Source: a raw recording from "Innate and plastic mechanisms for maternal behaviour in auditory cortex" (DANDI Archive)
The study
Isolated mouse pups emit ultrasonic distress calls made of repeated syllables. The authors imaged calcium in excitatory or inhibitory neurons of the auditory cortex of female mice (mothers, pup-naive virgins, virgins co-housed with a mother and litter) while playing pure tones, recorded pup calls, or calls morphed in tempo. They ask how much cortical sensitivity to calls is innate and how experience with pups and oxytocin shape it.

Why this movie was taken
It is one of many recordings in the collection, not chosen for its content, and may be uneventful. It shows the left auditory cortex of a lactating mother (C57BL/6) in vivo, by two-photon imaging of a calcium indicator (type not recorded) in excitatory neurons; a cell brightens as calcium rises with firing. Pup calls with changed intervals between syllables were played, but sound times are not stored. One grey panel; scale not recorded. The clip covers 0 to 59.14 s (232 frames, about 0.26 s apart), an excerpt from raw frames 75-308 of 855. A running mean of 3 frames (0.8 s) and slight smoothing blur fast changes. Contrast is fixed; motion and bleaching are uncorrected. The picture may be rotated or mirrored.

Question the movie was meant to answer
Do excitatory neurons in a mother's auditory cortex change in calcium signal while tempo-morphed pup calls are played, and which cells, when and how strongly?

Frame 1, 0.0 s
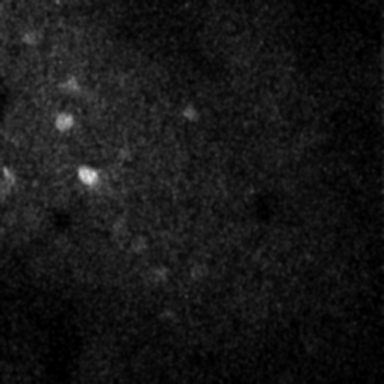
Excitatory neurons of a mother's auditory cortex, mostly pyramidal cells, sit here in a mesh of dendrites and axons that also carries the indicator. In such cells, sound-driven input from thalamus and neighbouring cortex triggers spikes, calcium enters through voltage-gated channels, and the indicator brightens within a fraction of a second, then fades over about a second or more as calcium is pumped out. Local inhibition normally keeps this firing sparse. The experiment asks whether these neurons respond to pup calls whose syllable intervals have been altered, a test of how tightly the maternal cortex is tuned to call tempo.

At the start, only a few cells stand out from dim neuropil: one very bright oval soma, a rounder, moderately bright neighbour, and several faint somata, one of them tapering as if into a dendrite. The bright pair may be firing, but one frame cannot separate high calcium from strong indicator expression or good focus. Both look filled rather than ring-shaped; indicator inside the nucleus, as seen in overexpressing cells elsewhere, is one possible reason, so their brightness may be partly steady. The small dark gaps are probably blood vessels. Rises and decays from this baseline will show which cells are active.

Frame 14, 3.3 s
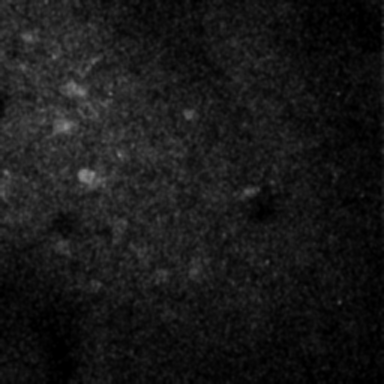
The brightest oval neuron is probably coming down from firing that began before the clip. It stays near its starting level for about the first second, then dims steadily to about 40% of that signal by 3.3 s. Its rounder neighbour fades by a similar fraction, and a cell cut off by the border of the imaged area fades too, while the faint tapering soma does not, which argues against bleaching or a uniform loss of light. Calcium pumps and exchangers clear a brief burst faster than this, so spiking may have tapered off gradually, or the indicator was heavily loaded. If so, much of the bright cell's light was not steady expression.

The last step needs caution: the round soma becomes angular, thin processes appear among the upper cells, and a bright patch emerges beside a dark gap. These probably reflect the brain shifting in depth, bringing other parts of the cells into focus, so part of the dimming may be movement. No soma shows a clear new response.

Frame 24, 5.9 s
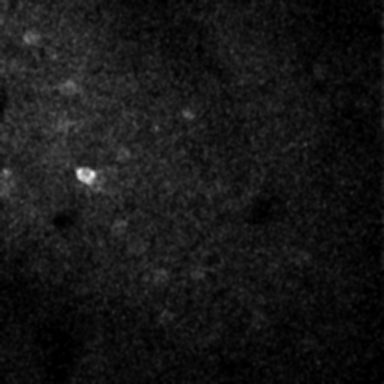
The brightest neuron from the start has probably begun a new burst of firing. It keeps dimming until about 4.6 s, recovers slightly by 5.4 s, then more than doubles within about half a second. Calcium entering through voltage-gated channels during a run of spikes would produce such a steep rise. It is not alone: the uppermost soma brightens about threefold between 4.6 and 5.4 s, just before the oval cell's steep climb, and the cell at the border of the imaged area brightens modestly over the same second. These near-coincident rises could reflect shared input, whether from a call or from spontaneous network activity, and without sound times the two cannot be separated.

The flare forms a ring around a dimmer nucleus, which corrects the earlier suggestion of indicator filling this cell's nucleus: it is at least partly excluded. Before the flare, the fine processes and the patch beside the dark gap fade while faint ring-shaped somata emerge, so the plane is shifting in depth. That may sharpen these cells a little, but the angular neighbour and other passive somata gain no comparable signal, so firing is the better explanation. The slower fading of other cells remains ambiguous.

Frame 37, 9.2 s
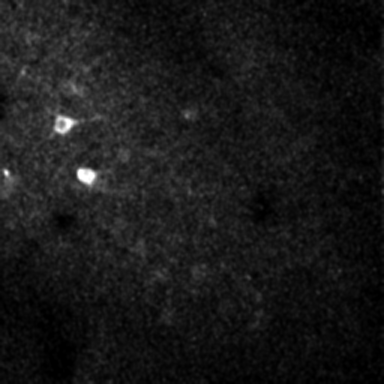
Activity has spread to a small, scattered group of excitatory cells. The oval neuron's flare was brief: about a third of its signal is gone by 6.9 s, as expected when calcium is pumped out after a short burst. The cell then fires again, more strongly, rising by 7.7 s and staying so bright from about 8 s that its nuclear ring is nearly lost in display saturation, so its peak cannot be judged. A small elongated profile at the border of the imaged area, perhaps a dendrite or part of a soma, lights up by 7.7 s and stays lit, possibly through shared input.

The oval cell's round neighbour, which had faded almost into the neuropil by 8.4 s, begins to rise at 8.7 s and brightens sharply by 9.2 s, showing a dark nucleus and a process running from its tapered side, probably a dendrite. A burst of spikes is the likely cause, and it shows that this cell, too, excludes at least some indicator from its nucleus. Fine processes and a reshaped soma above it suggest some depth shift, but the oval cell and a faint ring-shaped neighbour stay in place. The staggered onsets argue against one synchronous response, though call timing remains unknown.

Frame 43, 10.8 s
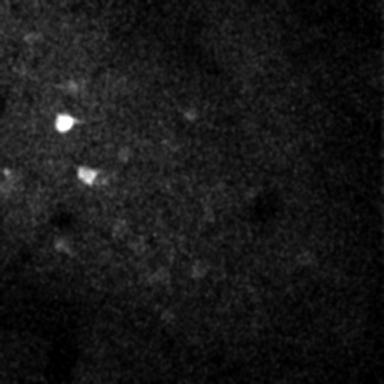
The round neuron is now the most strongly active cell, while the oval neuron winds down. Its calcium keeps climbing after 9.2 s: the soma saturates the display by 9.5-9.7 s, hiding the nucleus, and stays saturated to 10.8 s, so firing probably outlasted one brief spike cluster, although its peak and early decay cannot be read. At 9.5-9.7 s several thin processes radiate from its corners, probably dendrites of a pyramidal cell that filled with calcium as spikes propagated back into them. They fade by 10.8 s while the soma stays bright; in other cortical pyramidal neurons, too, calcium signals decay faster in dendrites than in the soma [PMC6974354].

Depth drift may contribute, since the oval cell becomes angular and the patch beside the dark gap returns, as at 3.3 s. The oval cell's gradual dimming, with the border profile fading too, still fits calcium clearance after its firing slowed. These opposite trajectories suggest separately timed drive, whether from calls or spontaneous activity.

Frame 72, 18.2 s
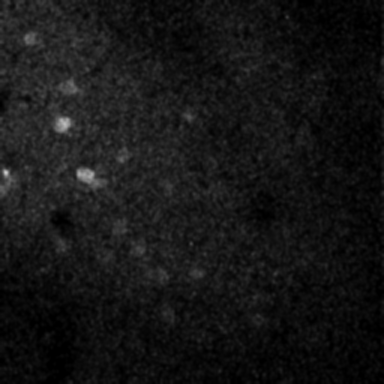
The excitatory neurons are firing in turn rather than together, and more of them take part than before. Between 11 and 14 s several dim somata flare briefly one after another: a small distant soma doubles by 12 s, a ring-shaped soma below the oval cell rises fourfold to a peak near 12.5 s, an upper cell shows a bright corner near 13.1 s, and a ring-shaped neighbour of the oval cell triples by 14.1 s. The clearest of these lose most of their gain within one to two seconds, as expected when pumps clear a short burst's calcium. Such a run across scattered cells could be a loosely timed response to calls or ordinary spontaneous firing.

The two large cells alternate. The round neuron's calcium falls between 12.0 and 14.3 s as its spiking slackens, while the oval cell rises, saturating by 13.8 s. By 15.6 s the round cell has flared back to saturation and the oval cell is dimming. Because neighbours move in opposite directions, depth drift or illumination is unlikely to explain these flares. The round cell's tapered process is clear at 10.8 and 15.6 s and barely visible when the soma is dim, which fits a dendrite filling with calcium during spiking.

The border profile lights up by 16.9 s as both large cells decline, which weakens my earlier suggestion that it shares the oval cell's input. By 18.2 s both are well down.

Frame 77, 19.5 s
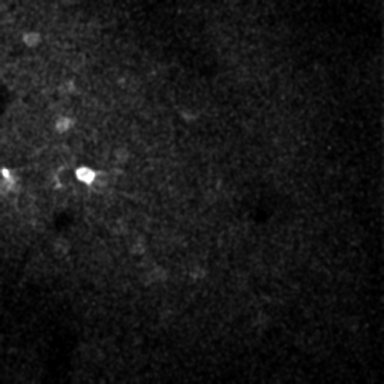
The oval neuron has begun another burst. It changes little until 18.7 s, then doubles in under a second, showing a ring around a dimmer nucleus at 18.9-19.2 s and saturating by 19.5 s. Short processes emerge from its corners as it rises, probably proximal dendrites filling with calcium as spikes propagate back into them. The border profile was already climbing by 18.4 s and leads it. Their rises overlap, so some common drive is possible again, though the offset argues against a single synchronous trigger.

Between these two, a thin, hooked process emerges from about 18.7 s and sharpens. It may be an active dendrite, but its owner is unclear. The tissue is probably also shifting in depth: the tapering soma loses its outline and several fine processes appear together. The round neuron meanwhile keeps fading smoothly from its 15.6 s burst, along a roughly exponential course with a time constant near 2.4 s, which is what calcium clearance after spiking stops should look like. Depth shift may enhance the oval cell's flare, but a jump this large in one cell still points to firing.

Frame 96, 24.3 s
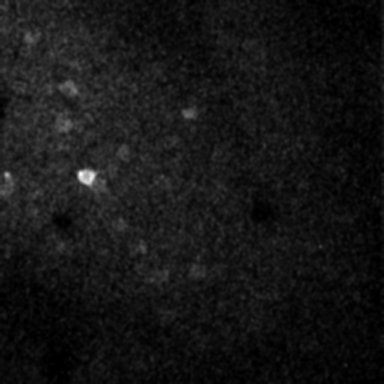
The excitatory network is quietening as the oval neuron comes down from its burst. Its soma is saturated from about 19.5 to 21.2 s, so spiking probably continued for at least part of that time. By 22.0 s the dimmer nucleus is visible again, and brightness then declines only slowly to 24.3 s, still well above its neighbours, with a small recovery near 23 s. Its 5.9 s flare lost a third of its signal in under a second, so this long, uneven tail suggests continued low-rate firing more than slow clearance of a larger calcium load.

The border profile fades over the same seconds. At 24.3 s it looks like a small bright spot on a faint rounded body, perhaps a process against a partly visible soma. The hooked process is nearly gone by 21.0 s while the oval soma is still saturated, through faster dendritic clearance or loss of focus.

The upper angular soma and a distant small soma become slightly clearer, which depth drift could explain, while the round neuron drains the last of its 15.6 s burst. No other soma clearly flares, so firing remains sparse.

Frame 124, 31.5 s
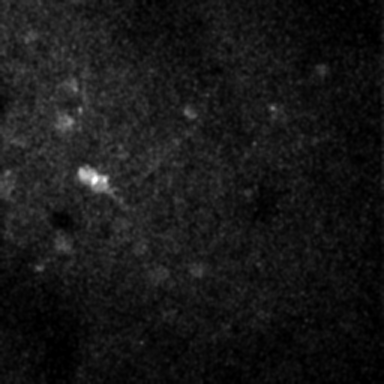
A neuron pressed against the oval cell has started a burst of its own, just as the oval cell winds down from another. The neighbour, a separate cell from the round neuron, stays a faint rounded soma through 30.7 s, then brightens several-fold by 31.5 s. A process is now visible from its far side, probably a dendrite filling with calcium as spikes invade it. The brightest spot lies where the two cells meet, perhaps because their signals overlap there.

The oval cell dims to 26.6 s, recovers to saturation by 29.4-30.2 s and falls again by 31.5 s. Its repeated recoveries favour renewed firing over slow clearance alone. The round neuron makes a modest rise between the two, roughly doubling to a peak near 31.0 s, so the three cells peak one after another within about two seconds. A distant cell with fine processes lights up from 24.6 s, peaks near 25.1 s and is almost gone by 27.9 s; its fast rise and roughly one-second decay fit a brief burst.

The oval cell's altered outline and new specks elsewhere suggest depth drift too, which may exaggerate this handover. Adjacent cells still show separate timing, so shared call drive remains unproven.

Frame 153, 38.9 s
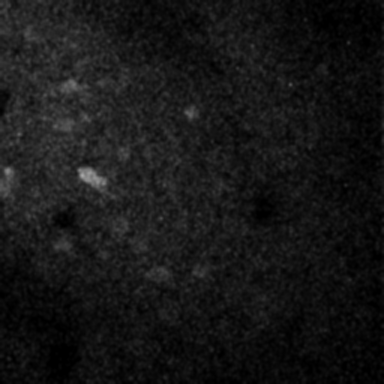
The adjoining pair of excitatory neurons is subsiding from strong bursts to weaker, alternating activity. Both cells lose much of their signal by 34.1 s as calcium is cleared. The lower cell's straight process is still clear at 32.8 s but nearly gone by 34.1 s, perhaps through faster dendritic clearance or loss of focus. At 35.3 s that cell outshines the oval one, but by 36.4 s the oval cell leads again, probably after a modest new burst. Both are dimmer by 38.9 s, though not at rest.

The border profile brightens at 36.4-37.6 s with the oval cell's recovery, then fades. Its compact bright spot again sits on a fainter rounded body, consistent with a soma and process. The upper cell with a bright corner flares briefly near 34.3 s, as it did near 13.1 s, and the small distant soma peaks modestly near 35 s, perhaps from a few spikes each. The round neuron returns to its low level after its small rise at 31 s. Without sound times, these small, staggered events cannot be assigned to calls.

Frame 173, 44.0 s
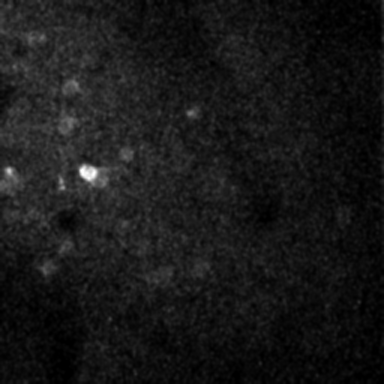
The oval neuron has probably fired two more bursts, with the border cell rising in step both times, more weakly the second time. Both brighten between 39.7 and 41.0 s, dim by 42.2-43.3 s and brighten again by 44.0 s. This repeated pairing strengthens the case for shared input, though call timing is still unknown. The adjoining neuron does not join in: at 44.0 s it is a faint ring beside its saturated partner, so drive remains selective.

Movement is real here: the tissue slides sideways between about 42.3 and 44 s, by roughly a tenth of a soma's width, and outlines blur and sharpen as if the plane shifted in depth as well. Following the oval cell through that slide leaves both rises and the dip between them intact, so the sideways movement does not create them, although a change of depth could deepen the dip. When the oval cell is dim it merges with its neighbour into an elongated shape, partly because that neighbour is still mildly bright. At 44.0 s upper somata sharpen into rings while a short process appears, perhaps the earlier hooked one. The small ring-shaped soma nearby gains modestly from 41.5-42.2 s, through weak firing or better focus.

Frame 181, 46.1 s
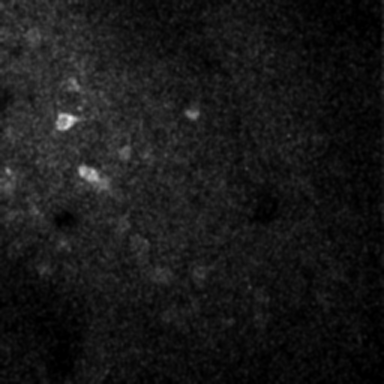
The round neuron has begun to fire again, after almost thirty seconds with only a small rise at 31 s, while the oval cell's burst winds down. It is a dim, rounded profile at 45.3 s, then brightens about threefold by 45.8 s and a little more by 46.1 s. Calcium entering during a run of spikes would explain the steep rise. The signal rings a dark nucleus and extends into a tapered corner and thin process, the same form this cell took at 9.2 s, so this is probably its proximal dendrite.

The oval cell dims steadily from 44.3 s as calcium is cleared, and again merges with its neighbour into an elongated shape. The border cell also dims modestly, consistent with their earlier pairing. The short process vanishes by 44.8 s and a spot appears beside the dark gap, suggesting depth drift. That shift precedes the flare, and nearby somata do not brighten with it, so firing is the better explanation. The round cell's late onset again argues against one synchronous drive.

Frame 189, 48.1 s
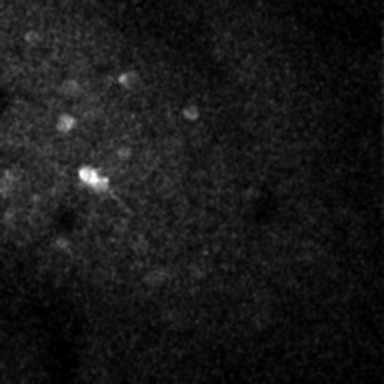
The adjoining pair of excitatory neurons has started to fire together, unlike at 44.0 s, when only the oval cell was active. Both are dim until 47.4 s. The oval cell then brightens by 47.9 s and nears saturation at 48.1 s, while the adjoining cell gains less but rises over the same half-second. A thin straight process emerges from the adjoining cell's far side as it brightens, as at 31.5 s, probably its dendrite filling with calcium as spikes invade it.

A separate upper neuron, not visible at 47.4 s, appears over the same half-second, brightest at one corner of a fainter rounded body; it flared briefly near 13.1 and 34.3 s too. Near-coincident onsets in three cells could reflect a common input, such as a call, but sound times are missing, and drift may have helped reveal the upper cell and the process.

The border cell stays dim, weakening its earlier pairing with the oval cell. The round neuron's burst was brief: about half of its gain is lost by 47.1 s and its process disappears, fitting calcium clearance.

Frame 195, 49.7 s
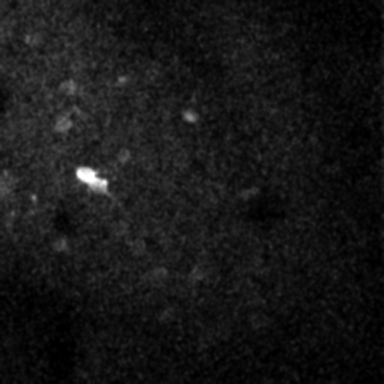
The adjoining pair of excitatory neurons sustains its shared burst, and the lower cell of the pair now joins more strongly than at 48.1 s, peaking near 48.6 s. The oval cell is saturated by 48.4 s and stays close to saturation through 49.7 s, so spiking probably continued beyond the onset, though its peak is hidden. The lower cell's straight process is clearest at 48.4-48.9 s, then nearly disappears by 49.7 s while its soma remains bright. Faster calcium clearance in a thin dendrite would explain this, but so would loss of focus.

The upper neuron that appeared with them shrinks to a small spot, so any response there was brief. A small profile beside the dark gap brightens to 48.9-49.2 s and fades, with specks nearby, perhaps parts of an active dendrite crossing the plane.

The round neuron keeps dimming after its 46 s burst, as its calcium is cleared. A forked process emerges beside it while it dims, the opposite of what a burst would produce, so depth drift probably contributes. The distant soma changes too little to read as a response.

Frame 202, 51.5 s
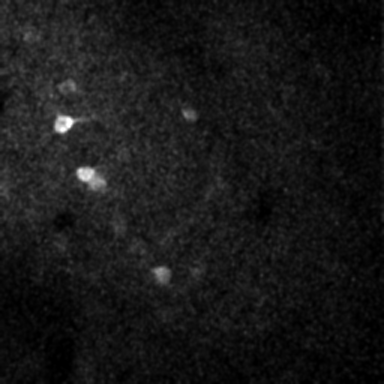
Two well-separated excitatory neurons start bursts almost together while the adjoining pair winds down. The round neuron is dim through 50.7 s, gains slightly at 50.9 s, then brightens about threefold by 51.2 s and further by 51.5 s, as expected when a run of spikes opens its calcium channels. Its nucleus stays dark, and a process extends from the tapered corner, as it did at 46.1 s, so its proximal dendrite is probably filling with calcium again. A faint soma beyond the adjoining pair, quiet until now, rises about fourfold over the same half-second, though it stays dimmer in absolute terms.

Shared input, such as a call, could recruit such distant cells, but chance or spontaneous network activity could too; the distant soma did not join the round cell's earlier bursts. The oval and adjoining neurons fade gradually without a clear new rise, so any common drive is selective.

The forked process disappears and an upper soma sharpens into a ring, suggesting some depth shift. It hardly explains either flare, because a faint soma right beside the distant one does not change.

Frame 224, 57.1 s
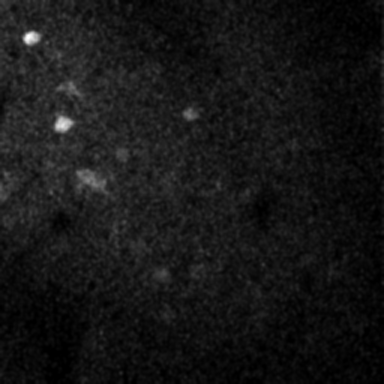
Firing passes to another excitatory neuron as the round neuron's burst deepens and then ends. The round cell saturates by 52.5 s and stays saturated through about 55.6 s, so spiking probably continued well beyond onset. It dims from 56.1 s as calcium is cleared. Its process fades between 53.3 and 54.3 s while the soma is still saturated.

The uppermost neuron, faint until 53.3 s, saturates within half a second, by 53.8 s, and dims from about 56 s. A spike burst best explains so large a jump in one cell. Starting over two seconds after the round cell, it did not share that cell's onset, though a later call could have driven it. The oval cell recovers slightly over the same moment, by 54.0 s, perhaps from a few spikes.

The oval and adjoining neurons then subside into a dim, elongated shape. The soma beyond them peaks near 52 s and loses most of its gain over the next few seconds. Depth drift probably contributes by 57.1 s: the upper soma turns angular, and the round cell looks filled although it is no longer saturated, unlike its ring at 51.5 s. Its final dimming may therefore be partly movement.

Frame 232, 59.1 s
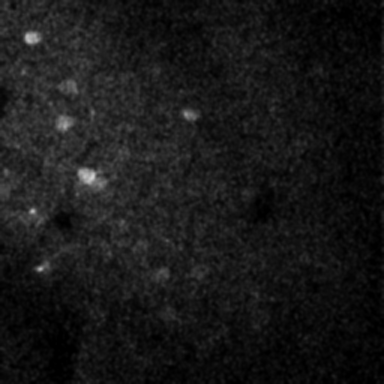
The oval neuron fires another burst as the two cells active before it wind down. It is still dim at 57.3 s, climbs through 57.9 s to a peak near 58.4 s, below its strongest flares, with a ring of signal around a darker nucleus, then loses about a quarter of that signal by 59.1 s. The adjoining neuron and the border cell stay dim, so this drive is selective, unlike the pair's shared burst at 48-49 s. The round neuron loses signal steadily and the uppermost neuron more gradually, as expected when calcium is cleared after spiking slows.

By 58.9 s two compact spots appear, one beside the dark gap and another farther off with a faint thin process. They may be active dendrites, but the upper soma changes from angular to rounded as well, so depth drift could have exposed them.

Across the clip, a few neurons fire repeated, mostly staggered bursts, with occasional near-coincident onsets. That answers which cells change and roughly when; saturation and drift limit how strongly, and without sound times, call tuning remains untested.

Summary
These excitatory neurons brighten when spikes admit calcium through voltage-gated channels and dim as pumps clear it; inhibition presumably keeps firing sparse. The oval neuron rises about ten times, peaking near 6, 8, 14, 20, 30, 36.6, 41, 44, 49 and 58.4 s. Its round neighbour, separate from it, saturates at 9.5-12, 15 and 52-56 s, with smaller rises at 31 and 46 s. A third cell, touching the oval one, flares at 32 and 48.6 s. The uppermost neuron flares at 54 s, after a small rise near 5.4 s. Dimmer somata flare once or a few times each, several of them in a run at 12-14 s.

After its 15 s burst the round cell fades along a smooth exponential of about 2.4 s, as calcium clearance would. Outlines and fine processes change throughout, suggesting depth drift; the only clear sideways slide, at 42-44 s, is small.

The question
Partly. Several excitatory neurons clearly change their calcium signal: the oval cell throughout, the round cell most strongly near 10, 15 and 54 s, the adjoining cell at 32 and 48.6 s, the uppermost cell at 54 s, the border profile at 8, 17-20, 37 and 41 s, and a lower soma at 52 s. The largest rises are several-fold within about a second, in single cells beside unchanged neighbours, so firing explains them better than drift. Saturation hides peaks, while smoothing and drift blur onsets and weaker changes. Without sound times the movie cannot show that pup calls caused any burst, or that altered tempo mattered. Scattered, staggered flares also occur in another field of this mother during unaltered calls, and in a pup-naive virgin during altered ones, so such bursting alone is not a sign of tempo sensitivity or motherhood.

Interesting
1. The border profile rises within about half a second of the oval cell in six of the oval cell's ten rises, more closely than shifting one trace in time against the other would produce. Yet it fires alone at 17 s and misses the bursts at 14, 30, 49 and 58 s, while the adjoining cell joins at 48 s but not at 44 s. The oval cell may draw on several inputs, each shared with different neighbours. Confidence is moderate, because one minute gives few events and optical overlap could mix the adjoining cells. Longer recordings with sound times, signal unmixing and paired recordings would test this.

2. Thin processes dim while their somata stay bright: the round cell's between 9.7 and 10.8 s, the adjoining cell's between 48.9 and 49.7 s. In other cortical pyramidal neurons calcium signals decay faster in dendrites than in the soma, and weaker somatic events fade along the dendrite [PMC6974354]. Confidence is low here, given drift. Fast volumetric imaging with a calcium-insensitive second label would separate these from focus loss.

3. A few cells produce most of the large flares, and the round cell looks filled at 0 and 59.1 s, though ringed at 9.2, 46.1 and 51.5 s. In awake rat auditory cortex, sounds strongly drive under 5% of neurons at any instant [PMC2214813], so these could be a highly active subset, or cells whose heavy indicator expression prolongs their signals. Confidence is low. Cell-attached recording, nuclear-exclusion measurements and silent-period imaging would help.

